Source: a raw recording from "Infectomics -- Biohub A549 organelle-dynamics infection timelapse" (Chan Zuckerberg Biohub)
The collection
Live A549 human lung adenocarcinoma cells carrying fluorescent reporters are filmed over time on a combined label-free and light-sheet microscope (Mantis), with and without flavivirus, to record organelle dynamics during infection. With this marker: 16 Zika fields (well B3) and 4 uninfected fields (well A3). Fields of one well may overlap.

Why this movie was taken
It is one Zika field (MOI 5, well B3), not chosen for what it shows. Left: fluorescence, green = TOMM20 (mitochondria; inferred from the plate name and signal pattern, as the archive labels the wells G3BP1), magenta = pAL17, a viral infection reporter. From general knowledge, not the record, sensors of this kind are anchored in the endoplasmic reticulum and are designed to move into the nucleus when cut by the viral protease. Right: label-free phase, one plane, same field. 67 frames, 30 min apart, 3 to 36 h after infection (first-frame time taken from archive metadata); 0.227 µm per pixel. Fluorescence is a projection that may miss part of the cell depth, shown at gamma 0.7 with fixed contrast; bright parts can saturate. Bleaching, drift and focus are uncorrected.

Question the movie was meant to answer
Do reporter signal, mitochondria and cell appearance change over this period, and if so when and in which cells?

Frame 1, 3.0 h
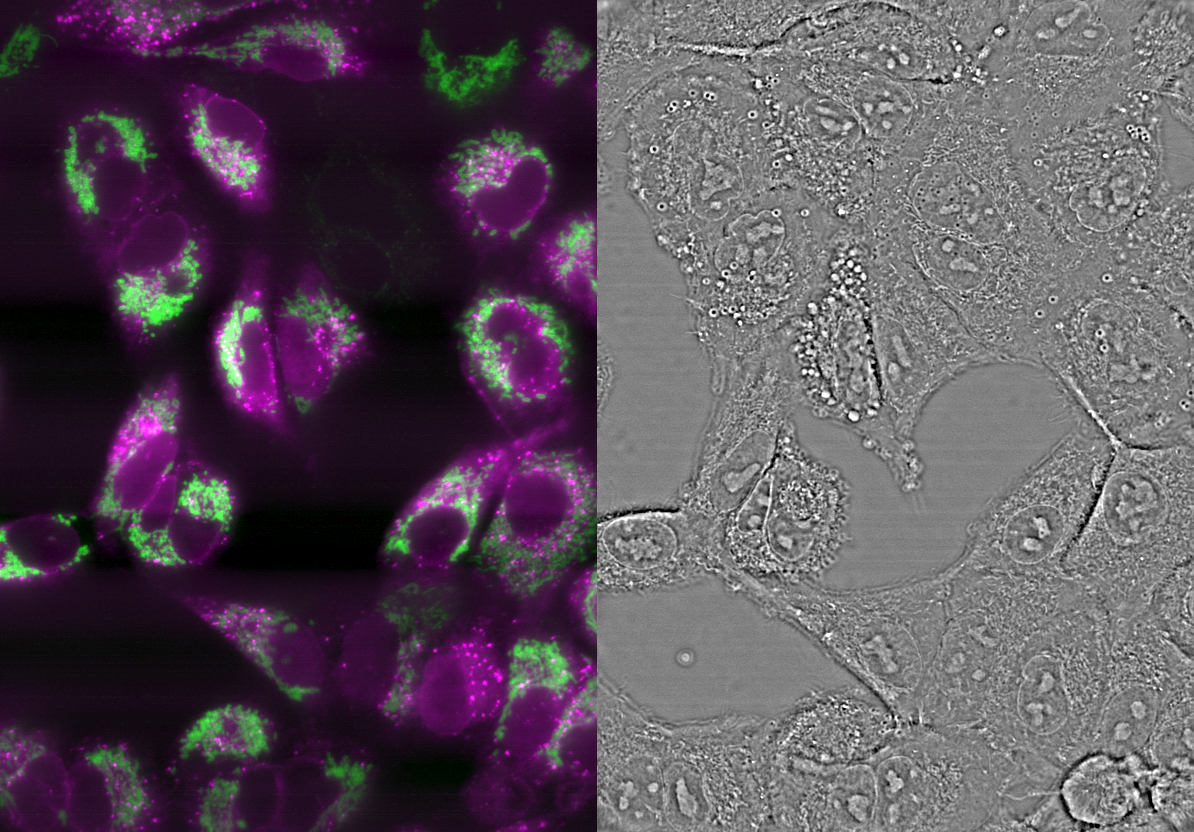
These A549 lung epithelial cells are at an early stage of Zika exposure and still look like a living, spread monolayer. In phase, most are flat and joined to neighbours around cell-free gaps, with smooth nuclear outlines and distinct nucleoli. One cell is packed with refractile droplets or vacuoles, and a few at the edge are rounded, either dividing or detaching; at 3 h neither can be pinned on the virus.

TOMM20, an import receptor of the outer mitochondrial membrane, shows short tubules and granules massed beside or around nuclei, where they supply ATP and take part in antiviral signalling. Its level varies between cells, probably through unequal expression.

Zika enters by endocytosis and translates its genome into a polyprotein at the ER, which NS2B-NS3 protease helps cut. If pAL17 is an ER-anchored sensor, that protease should release it into the nucleus. Here the reporter forms a perinuclear haze, some nuclear rims and bright puncta, possibly vesicles or aggregates. Many nuclei already carry diffuse signal, while others are darker than their cytoplasm. This could be leaky release or ER above and below the nucleus in the projection, so I take it as baseline: infection must be judged by each nucleus gaining signal relative to its own cytoplasm.

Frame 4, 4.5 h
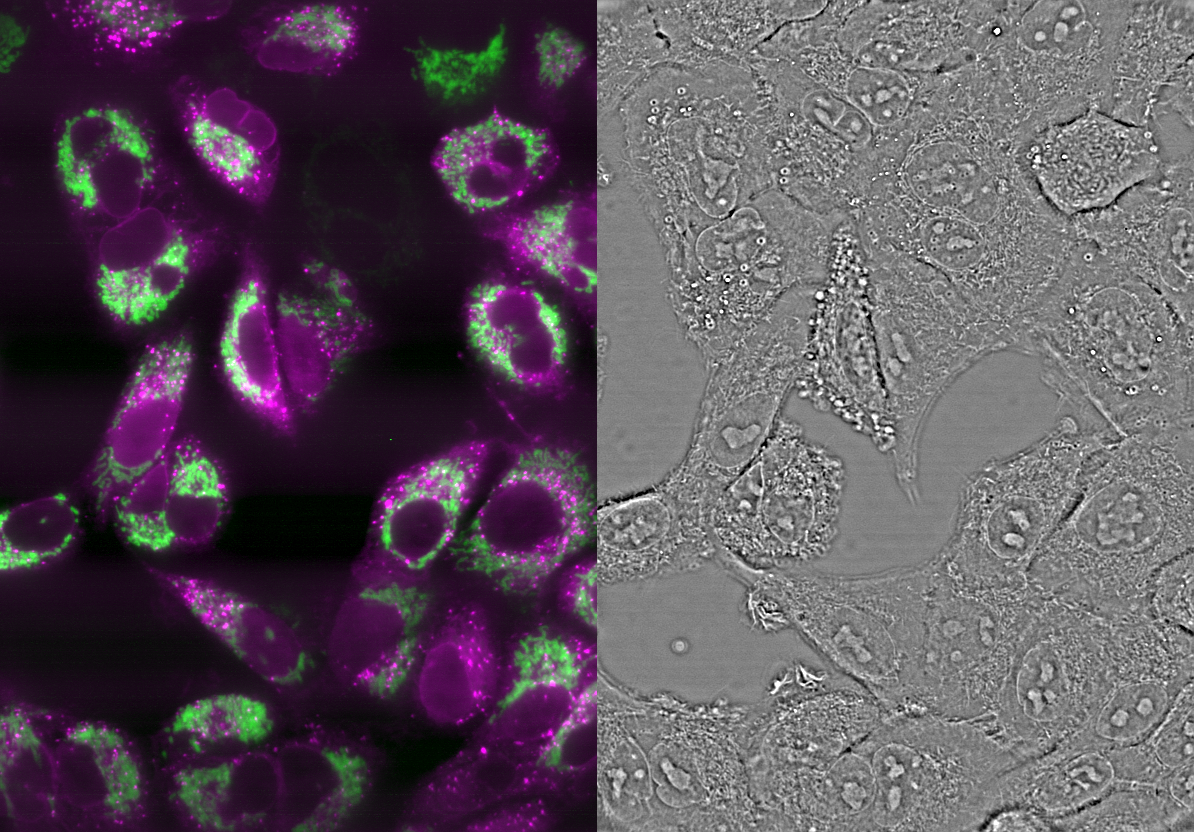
The cells are still behaving as a motile, living epithelium, with no sign yet that viral protease is releasing the reporter. No nucleus gains a lasting pAL17 signal over its own cytoplasm, and one beside the gap stays clearly darker as mitochondria spread around it. This fits known flavivirus timing: incoming genomes must be translated and amplified before much NS2B-NS3 accumulates.

Cell shape changes faster. Cells bordering the gap throw up brief ruffles, probably actin-driven, while the stretched cell at the top draws in its process. An upper-right cell contracts abruptly between 4.0 and 4.5 h and its mitochondria surround the nucleus; mitotic entry, detachment or stress could each explain this. The rounded cells at the lower edge are replaced by flat ones by 3.5 h, so respreading after division is plausible.

One nucleus develops a crease traced by pAL17 and matched in phase, supporting a reporter pool in the nuclear envelope, which is continuous with ER. Mitochondria shift position but keep their tubular-granular form.

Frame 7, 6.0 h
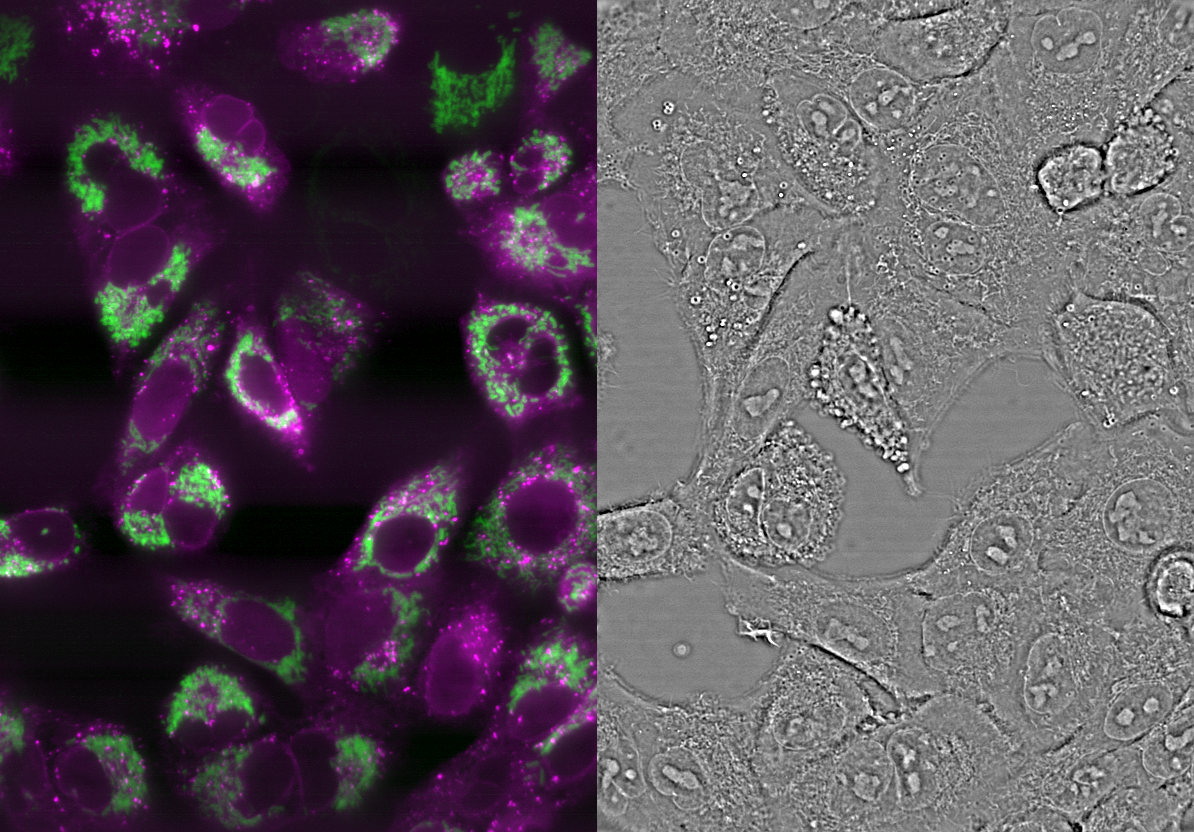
The A549 cells are still cycling 6 h into Zika exposure. The upper-right cell that contracted earlier was entering mitosis, which settles the alternatives I left open: it is a tight sphere at 5.0 h, two touching daughters at 5.5 h, and these begin to lose their roundness by 6.0 h. Its mitochondria scatter around a dark centre, probably the chromosomes and spindle, and both daughters inherit TOMM20-marked mitochondria and pAL17 puncta.

Its neighbour below may follow: between 5.5 and 6.0 h it contracts, its nucleoli fade in phase, and mitochondria ring an irregular clear zone crossed by pAL17, much as the first cell looked at 4.5 h. A round cell also sits at the right edge, fate unknown.

No interphase nucleus clearly gains pAL17 over its cytoplasm, so protease activity remains undetected. Nuclear-envelope breakdown can mix the two pools, so dividing cells should not be scored. The droplet-filled cell draws in its upper end, leaving a thin strand, probably a retraction fibre, while its nucleus stays dark.

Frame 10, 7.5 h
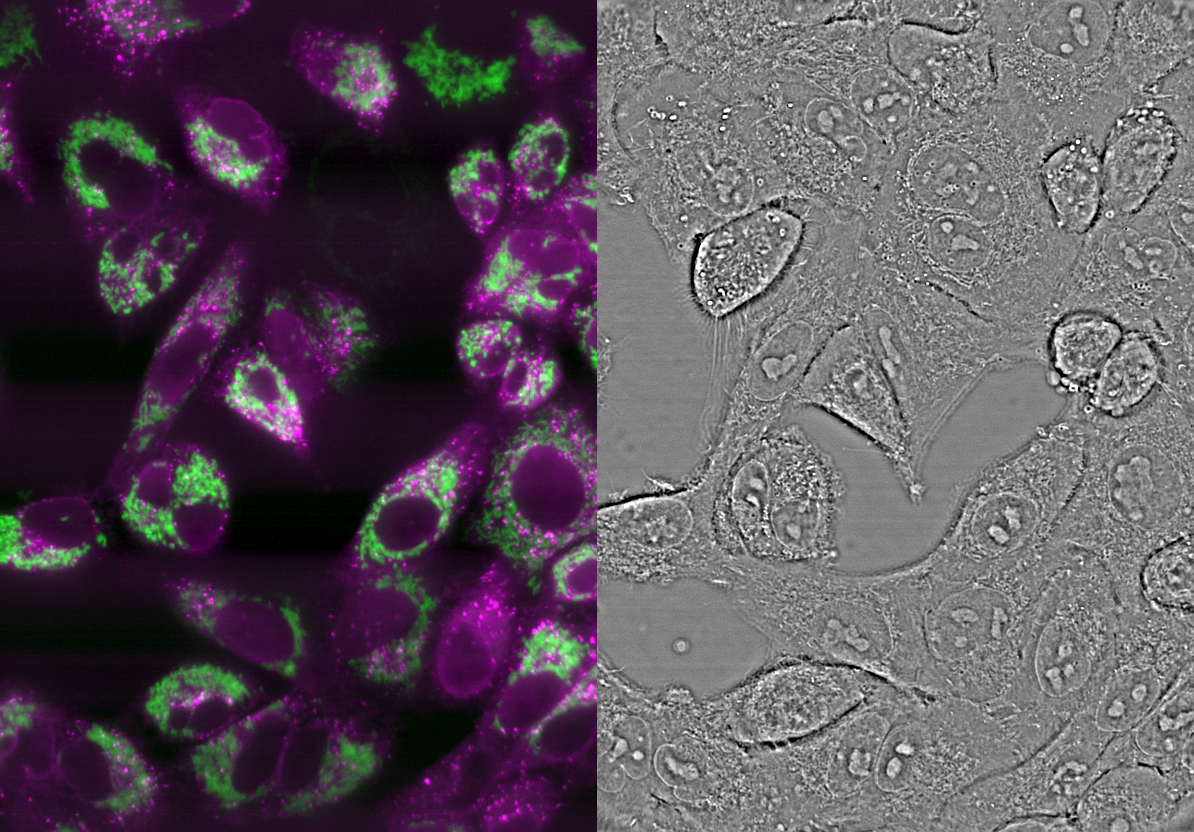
The A549 cells keep dividing, and the neighbour I suspected does complete mitosis. It is a sphere with fragmented-looking, scattered mitochondria at 6.5 h, constricts amid vigorous blebbing at 7.0 h, and is two rounded daughters at 7.5 h. Such blebs are common when cortical actomyosin pressure peaks during cytokinesis. The earlier daughters are respreading, their mitochondria gathering around re-formed nuclei.

A flat cell bordering the left gap contracts abruptly between 7.0 and 7.5 h, leaving retraction fibres on the substrate, while its mitochondria disperse and its nuclear outline fades. Mitotic entry is likely, though stress remains possible.

The droplet-filled cell loses its refractile bodies within the same half hour and spreads into a smooth triangle, its mitochondrial ring loosening. I now think many were surface blebs, reabsorbed as adhesion recovered, rather than stored droplets or vacuoles.

Its nucleus stays dark, and no interphase nucleus convincingly gains pAL17 over its cytoplasm, so protease release remains undetected.

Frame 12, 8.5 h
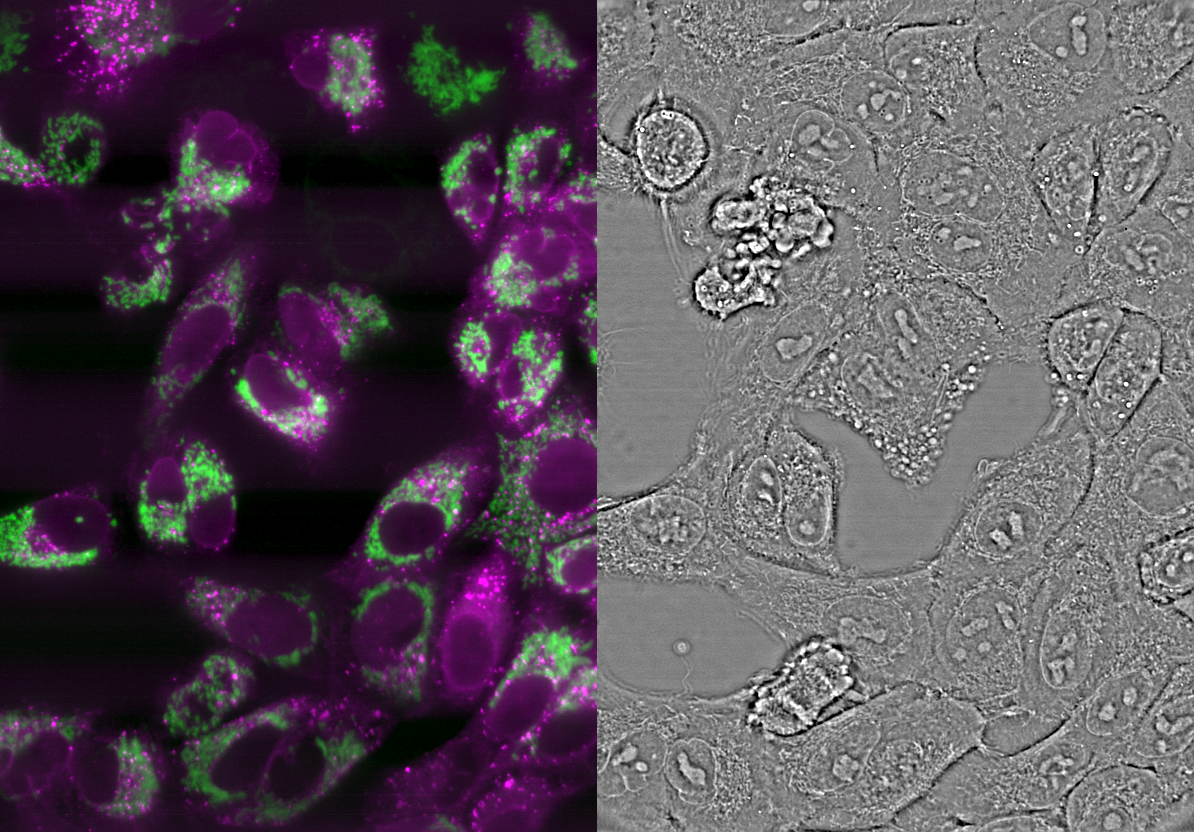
Mitosis continues 8.5 h into exposure. The cell bordering the left gap becomes a sphere with ringed mitochondria at 8.0 h, confirming the mitotic entry I suspected. By 8.5 h it is a violently blebbing, two-lobed mass with mitochondria in both parts, so cytokinesis is likely. A lower cell follows the same course, rounding by 8.0 h, then elongating and blebbing. Apoptosis could also bleb like this; respreading daughters would exclude it. A cell above the left gap rounds between 8.0 and 8.5 h, its mitochondria ringed, while the right-hand daughters flatten and rejoin the monolayer.

The triangular cell keeps spreading, but refractile beads return along its margin, so complete bleb reabsorption was too simple; recurring blebs or redistributed vesicles both fit. Its dark nucleus broadens and stands out less from 8.0 h, but nuclear pAL17 does not rise. The cytoplasm around it loses about a quarter of its signal as the cell flattens, which raises the ratio to only about half. This gives no evidence of protease release.

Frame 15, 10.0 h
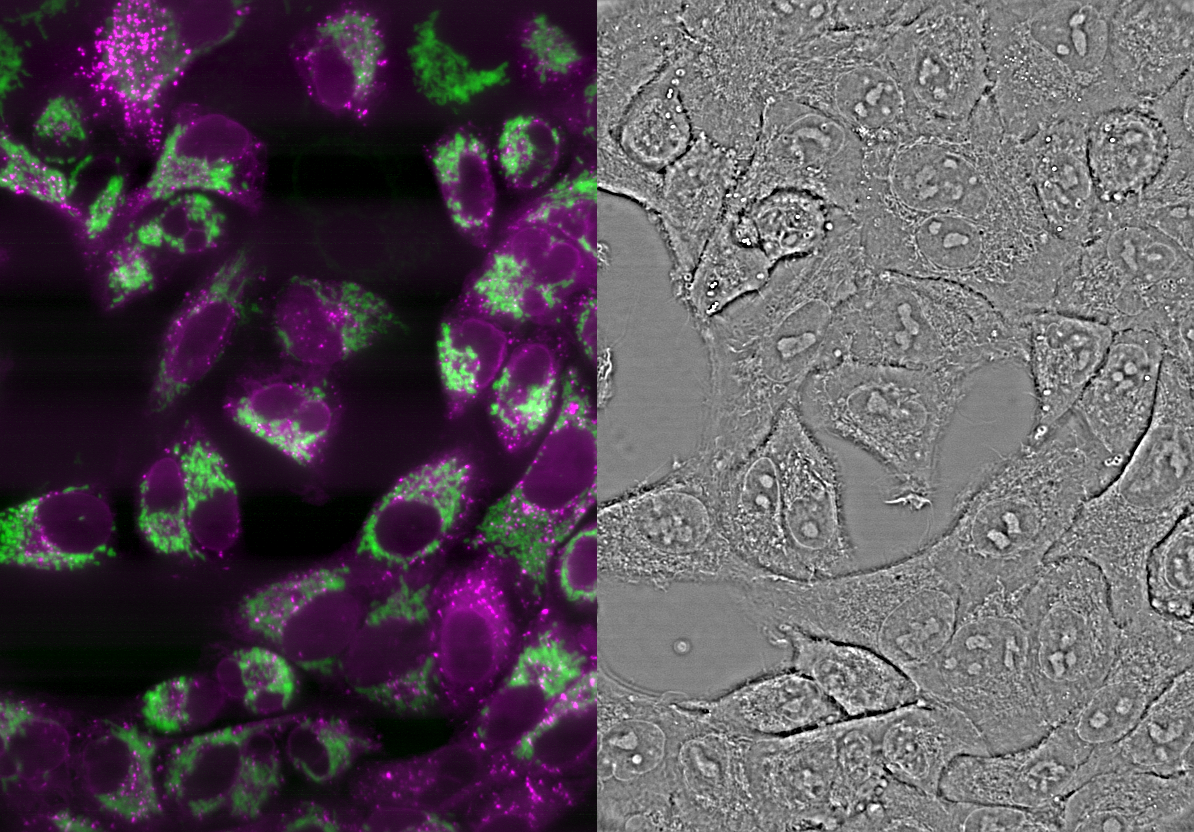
The A549 cells complete a burst of divisions, so Zika exposure has not stopped mitotic exit by 10 h. At the left gap, the blebbing mass resolves into two cells: one is smooth by 9.0 h and then spreads, while its sister stays rounded, with mitochondria around an oddly partitioned clear centre. The lower cell becomes two smooth daughters by 9.0 h that flatten together. These outcomes make cytokinesis the better reading of the blebs than apoptosis. The upper-left sphere also splits between 9.0 and 9.5 h. An upper-right cell rounds by 9.5 h; if it is one of the recent daughters, contraction is likelier than another mitosis.

The triangular cell sheds its marginal beads between 9.0 and 9.5 h and draws in its tip, leaving a residue, while mitochondria spread around a creased nucleus. Transient blebbing fits again.

Its nucleus still holds only about half the pAL17 of its cytoplasm. Puncta overlie its neighbour's nucleus, but this is not diffuse release, and the brightest lower cell keeps more reporter in its cytoplasm. Protease activity remains undetected.

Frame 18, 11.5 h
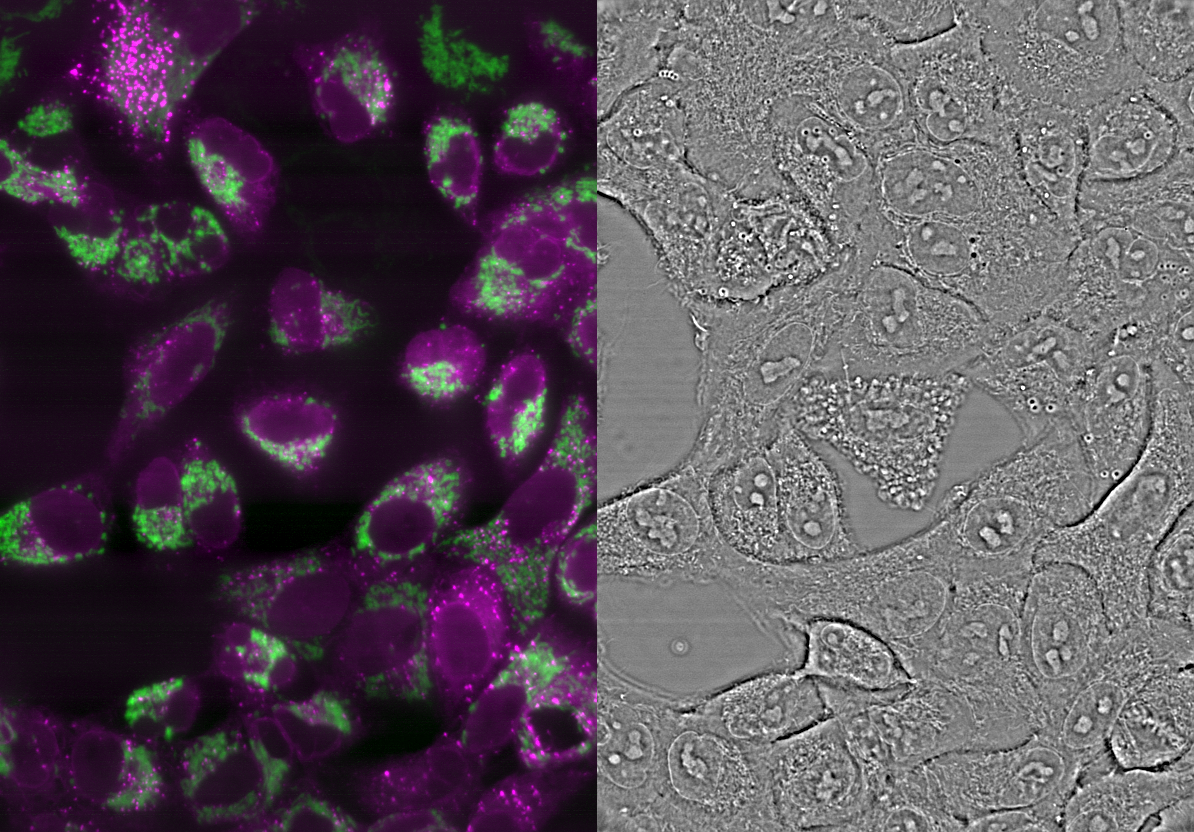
The A549 cells continue to divide and remodel at 11.5 h, and one division near the left gap may have failed. Its rounded product and neighbour flatten into what looks like one rough-textured mass, with mitochondria threaded between several clear, nucleus-sized compartments. Regressed cytokinesis or a multilobed nucleus would explain this, so my earlier "two cells" was too firm; overlap remains possible. At the lower right, a cell rounds and shows a bar-like centre that excludes mitochondria and pAL17, probably a metaphase plate. The upper-right cell flattens as a single cell, supporting contraction over mitosis.

The triangular cell abruptly becomes covered in beads between 10.5 and 11.0 h, now across its whole surface, while its mitochondria gather into a crescent beside a smoother nucleus. Recurrent blebbing fits best; vacuolation or early injury remain open.

That nucleus loses its crease and looks more even, yet it still holds only about half the pAL17 of its cytoplasm. A right-hand daughter rounds up by 11.5 h, so puncta and cytoplasm overlie its nucleus in the projection. Neither cell shows protease release.

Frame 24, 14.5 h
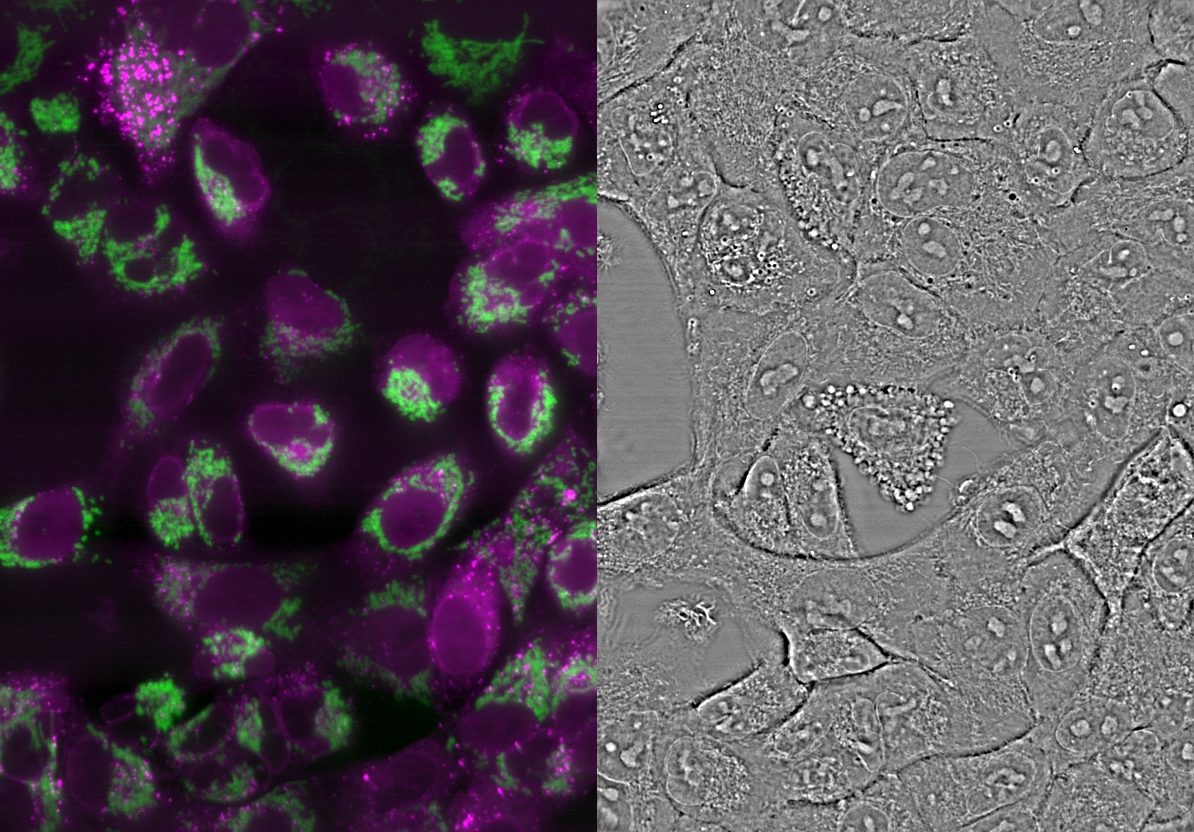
The first interphase nuclei now gain pAL17, so viral protease may be starting to free it. Between 13.5 and 14.5 h, the nucleus of the cell at the right edge of the small gap rises from about 0.6 of its cytoplasmic signal to nearly equal, with little change of shape. The brightest lower cell's nucleus also draws level with or exceeds the mitochondria-rich cytoplasm by 14.5 h. Nuclei in uninfected fields stay darker than their cytoplasm at these times.

In the triangular cell, a bright pAL17 patch grows from 13.5 h within the mitochondrial crescent, against an indented nuclear edge, while surface beads become fewer and larger at the margin. In other work, Zika gathers ER into compact replication compartments beside the nucleus (PMC10754076), so an early compartment is possible. ER crowding or aggregation in a contracting, stressed cell fits too. Its nucleus remains clearly darker than its cytoplasm. A second cell, above and to the left, also develops marginal beads.

Division continues: the lower-right metaphase cell has flattened by 12.5 h, and a lower neighbour rounds at 12.0–12.5 h, then respreads, probably as daughters. A right-hand cell retracts into an angular shape by 14.5 h, for unknown reasons.

At the left gap, the mitochondria separate into two groups around distinct nuclei, which weakens my failed-division reading and favours overlapping cells, although one still looks partitioned.

